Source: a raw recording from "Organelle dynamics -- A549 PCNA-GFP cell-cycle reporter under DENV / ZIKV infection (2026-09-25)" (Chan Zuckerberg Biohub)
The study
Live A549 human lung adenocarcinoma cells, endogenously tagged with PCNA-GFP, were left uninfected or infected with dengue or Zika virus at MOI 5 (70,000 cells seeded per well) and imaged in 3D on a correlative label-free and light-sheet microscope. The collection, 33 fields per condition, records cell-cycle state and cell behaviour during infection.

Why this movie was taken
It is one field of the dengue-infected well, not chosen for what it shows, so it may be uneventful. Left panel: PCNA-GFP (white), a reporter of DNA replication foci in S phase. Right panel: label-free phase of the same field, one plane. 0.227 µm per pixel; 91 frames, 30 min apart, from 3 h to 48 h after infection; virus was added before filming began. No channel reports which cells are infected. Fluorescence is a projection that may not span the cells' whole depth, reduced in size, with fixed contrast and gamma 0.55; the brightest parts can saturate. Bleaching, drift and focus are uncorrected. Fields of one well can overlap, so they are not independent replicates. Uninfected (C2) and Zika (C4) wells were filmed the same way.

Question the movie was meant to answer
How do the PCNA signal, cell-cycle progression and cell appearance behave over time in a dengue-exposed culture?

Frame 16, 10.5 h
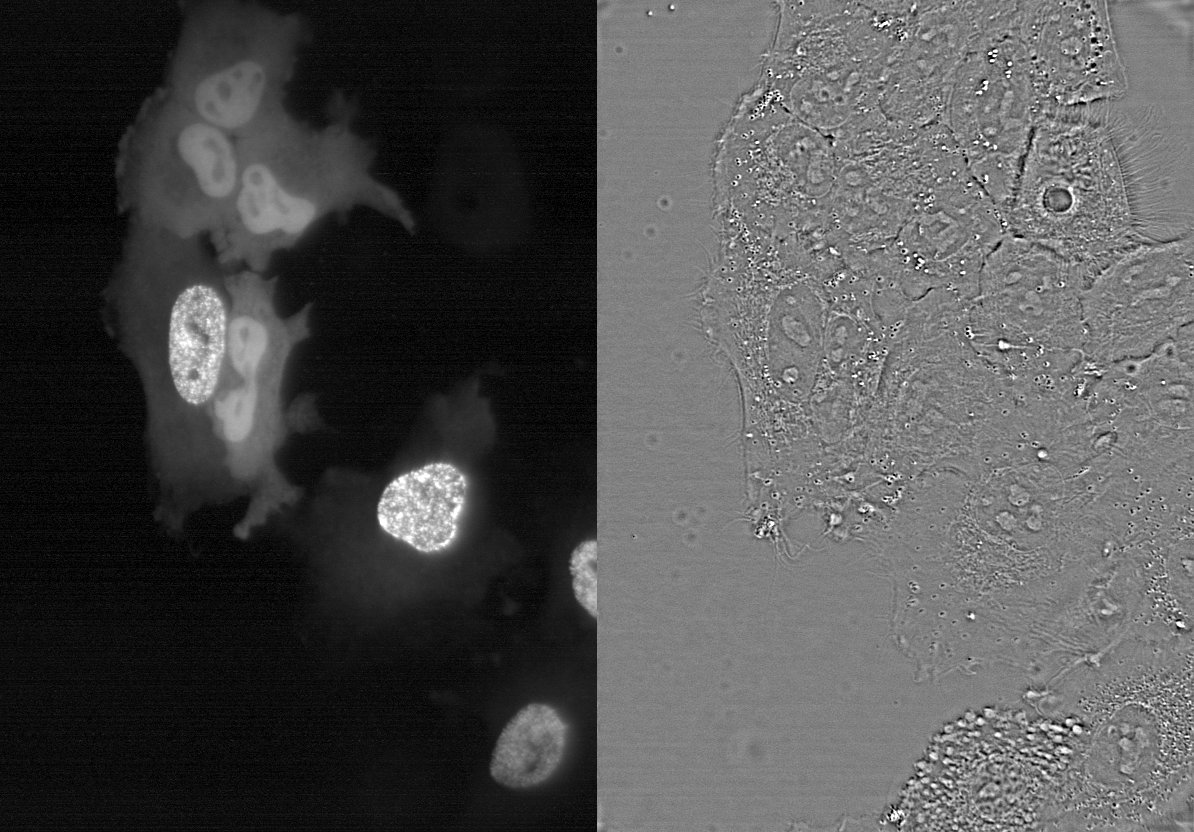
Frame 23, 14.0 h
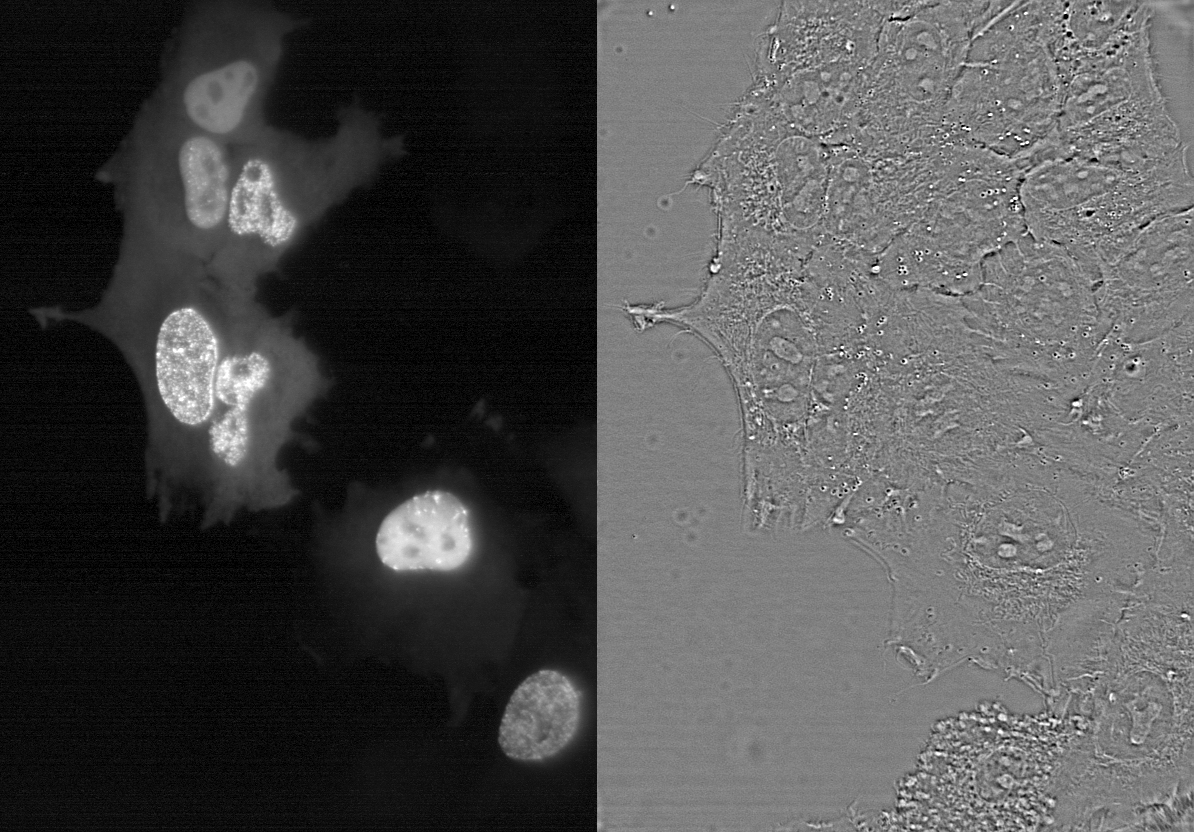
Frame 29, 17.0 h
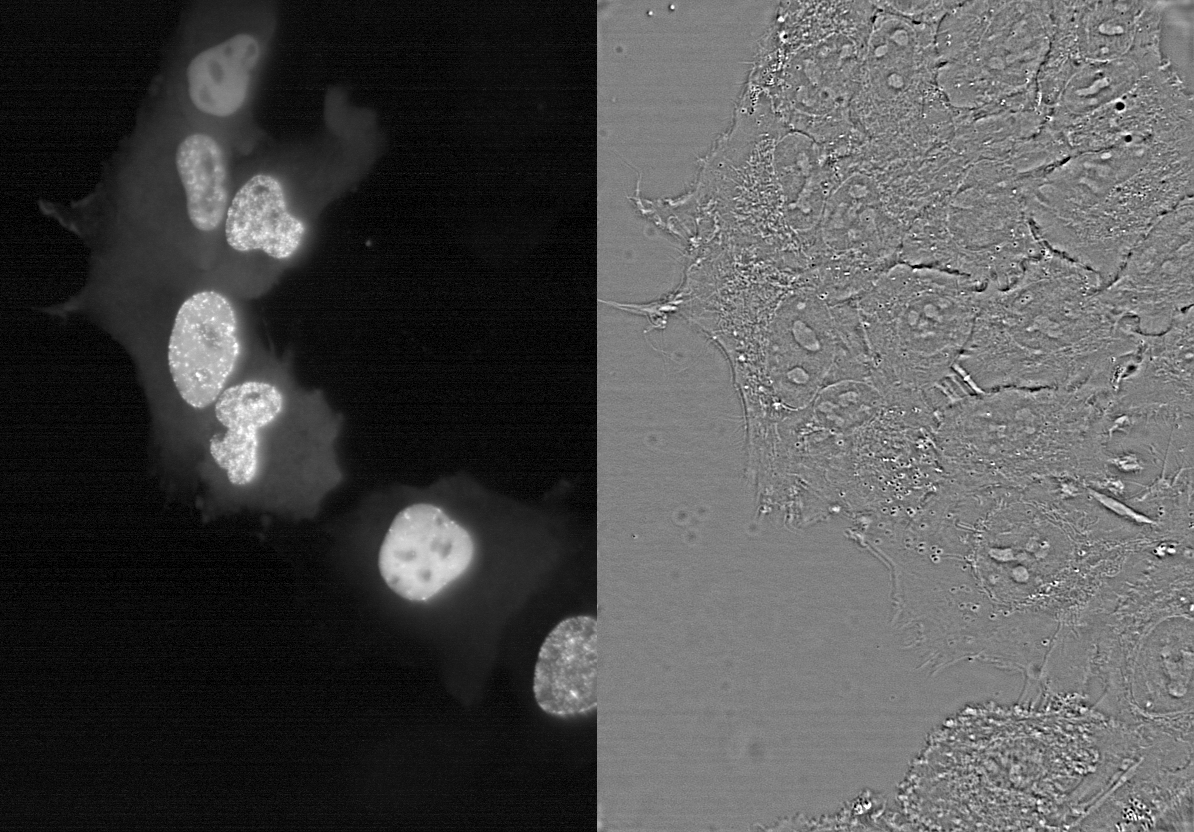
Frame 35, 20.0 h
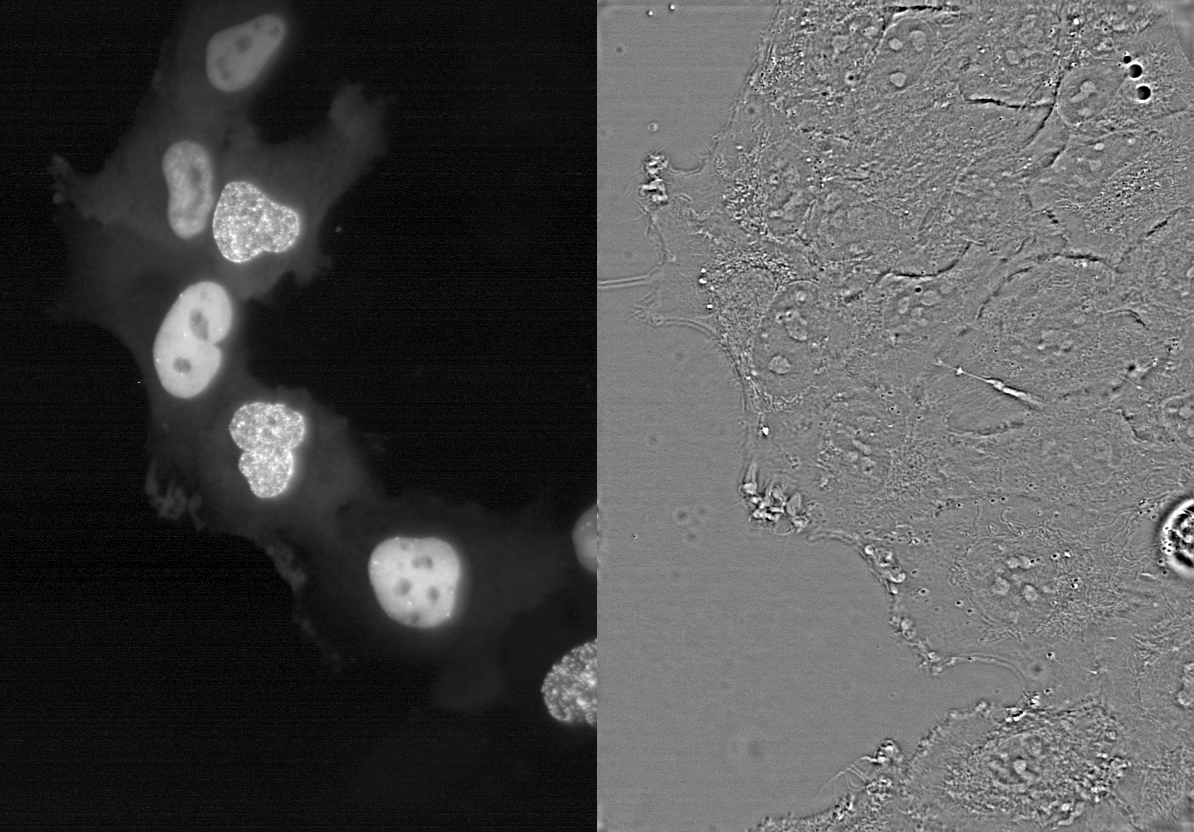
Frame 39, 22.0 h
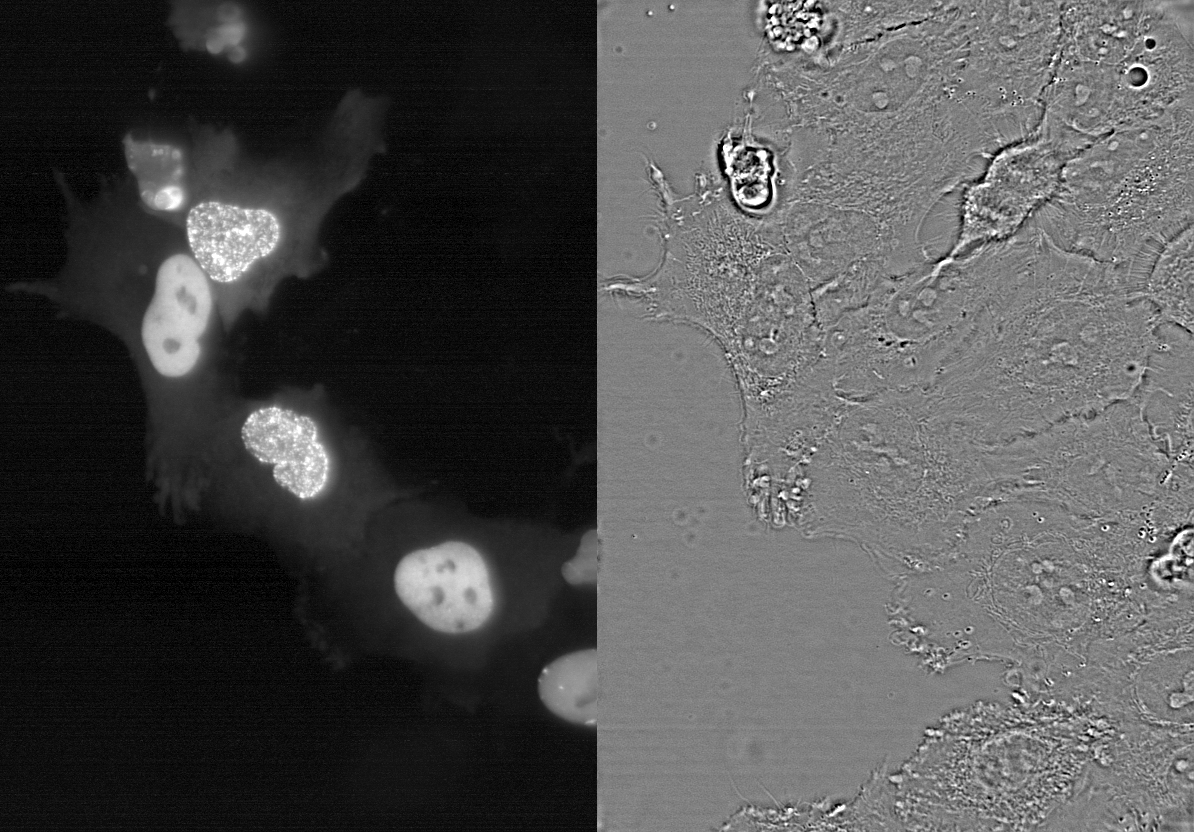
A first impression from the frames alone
Replication foci disperse for about half an hour, then return as large late foci. Frames: strong foci through 16.5 h become mostly diffuse PCNA with small residual foci at 17.0 h. Foci regather at 17.5-18 h, become few and very large by 19.5 h, and vanish by 20.0 h. Neighbouring nuclei keep their focus contrast at 17.0 h, so a field-wide focus loss is unlikely. Established: S phase runs through ordered replication patterns. Inference: this is a near-complete clamp-unloading gap between the mid and late programs, or a brief checkpoint pause. The cell later stalled and died, so the gap might have been pathological.

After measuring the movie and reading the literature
DNA-copying sites briefly dissolve, then return
In one nucleus of a dengue-exposed culture most PCNA sites, which mark DNA copying, melted into an even glow within half an hour and re-formed over the next hour; three other nuclei in virus-exposed fields did something similar, but whether the virus causes it is untested.

What could not be tested comes first: no raw stack, EdU, infection marker or fast imaging is available, so cause, mechanism and an actual halt in synthesis are inferred.

PCNA is the clamp that holds polymerases on DNA; its foci mark where a nucleus is copying its genome. The margin nucleus entered S phase at frame 5 and left it after frame 34. At frame 29 (17.0 h) its foci largely dissolved: contrast fell from 0.081 to 0.036, the diffuse level rose, and summed signal fell about 10%, partly through saturation. Contrast was 0.061 and 0.083 in the next two frames, and the usual few large late foci followed.

Lost focus is unlikely. Remaining foci stayed sharp and the three other S-phase nuclei were unchanged. The edge did soften slightly, and the projection may not span the nucleus, so the raw stack still matters. Focus maps across the gap correlate as well as ordinary pairs two frames apart: the programme resumed with no reset.

Three other nuclei in the five further movies behaved similarly. A Zika-exposed nucleus dipped and recovered. A nucleus in dengue field 0205 lost most foci for about 2.5 h while stable ones remained. A weaker early-type case lies in dengue field 0353. Two uninfected fields gave none above threshold, in 347 nucleus-frames against 4 events in 393.

The evidence for a viral cause is thin. Late-S traces give 3 of 13 against 0 of 15 (p=0.087, post hoc); automatic calls alone give 2 of 13 (about 0.21). There is one well per condition. One uninfected nucleus has a shallow dip at a similar stage, and the three late-S events start 5 or 6 frames before the last S frame, which suits a scheduled pause. Variable duration and the early-type case suit an episodic one. I put a cause in infection at 35%.

Fates differ: the main cell was lost at 30 h, the Zika cell appears to have divided, and the 0205 cell survived, so the dip is not simply a step towards death.

The nearest paper opened, PMC3447815, describes PCNA leaving early sites and joining later ones, but the passages read show no whole-nucleus dispersal and return. The integrated stress response slows forks within an hour (PMC7366693) and is activated by dengue and Zika (PMC10653888, abstract); it remains a lead, and histone shortage would delay PCNA removal. The record reports no such event, and ten searches of open papers found no description of it. Blind scoring of all fields should come next.

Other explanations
1. Scheduled pause between the mid and late patterns, mostly missed at 30-min sampling (25%). For: the three late-S events begin 5 or 6 frames before the last S frame, and the shallow uninfected dip (0133 track 11) is 7 before. Against: 0 of 15 uninfected late-S traces show a comparable deep dip, although recovery of about 1 h should often be caught; durations vary; one of four events is in a fine early-type pattern.
2. Sporadic replication stress or an intra-S checkpoint pause unrelated to virus (25%). For: infection status unknown; p=0.087. Against: 0 threshold events in 347 uninfected nucleus-frames.
3. Light damage (10%). For: repeated imaging. Against: uninfected wells filmed alike. Not separately tested.
4. Projection, focus or z-range artefact (5%). For: the raw stack is unseen, the projection may not span the nucleus, and edge width rose 1.5 to 2.0 px. Against: sharp residual foci, raised diffuse level, unchanged neighbours, graded recovery, a 2.5 h case. Edge and spot sharpness were not measured in the other three nuclei.
5. A step towards death: not supported. The main cell was lost or rounded at 30 h, but the Zika cell appears to have divided near frame 45 and the dengue 0205 cell finished S and persisted.

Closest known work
Nearest opened: PMC3447815 (passages read): live endogenous PCNA with ordered early, mid and late patterns; PCNA leaves early sites for the nucleoplasmic pool and joins later sites; low hydroxyurea lengthens S phase with persistent small foci. Same: reporter type, staged patterns, dissociation and reassociation. Differs: the passages read describe site-to-site exchange, not most foci of one nucleus dispersing together and returning; no virus. That whole-nucleus episode is what is left as new.
PMC7366693 (passages read): the integrated stress response cuts fork progress within 1 h, partly rescued by inhibitors; virus infection named as a trigger; cites delayed PCNA removal on histone shortage. Differs: fibre assays and drugs, no live PCNA in the passages read, no flavivirus.
PMC10653888 (abstract only): dengue and Zika activate eIF2alpha phosphorylation, peaking at 24 h, dependent on PKR. Differs: no DNA replication.
PMC9093132 (title and abstract opening only): Zika causes DNA damage and unscheduled mitosis in neural progenitors. Differs: not a transient S-phase pause.
PMC6546911 (abstract only): ATAD5 complex unloads PCNA; a possible mechanism, not the event.

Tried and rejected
Drift, illumination and duplicate-frame explanations; focus loss is unlikely but not excluded without the stack. Dip in uninfected 0221: frame-wide dimming. First edge-width measure returned no values and was replaced. Reset of the pattern: not seen. Link to death: fates differ. Dengue 0353 track 2, frame 34 (0.049 to 0.040): too small to count. Uninfected 0133 track 11 (0.039 to 0.031 to 0.042): shallow and below threshold, not viewed as images, kept as evidence against. The automatic drop-and-return test missed the 2.5 h case, so it is not fully sensitive and its zero in uninfected fields is weaker for it; aligned traces cover late S only. Broken tracks and edge nuclei were not recovered.

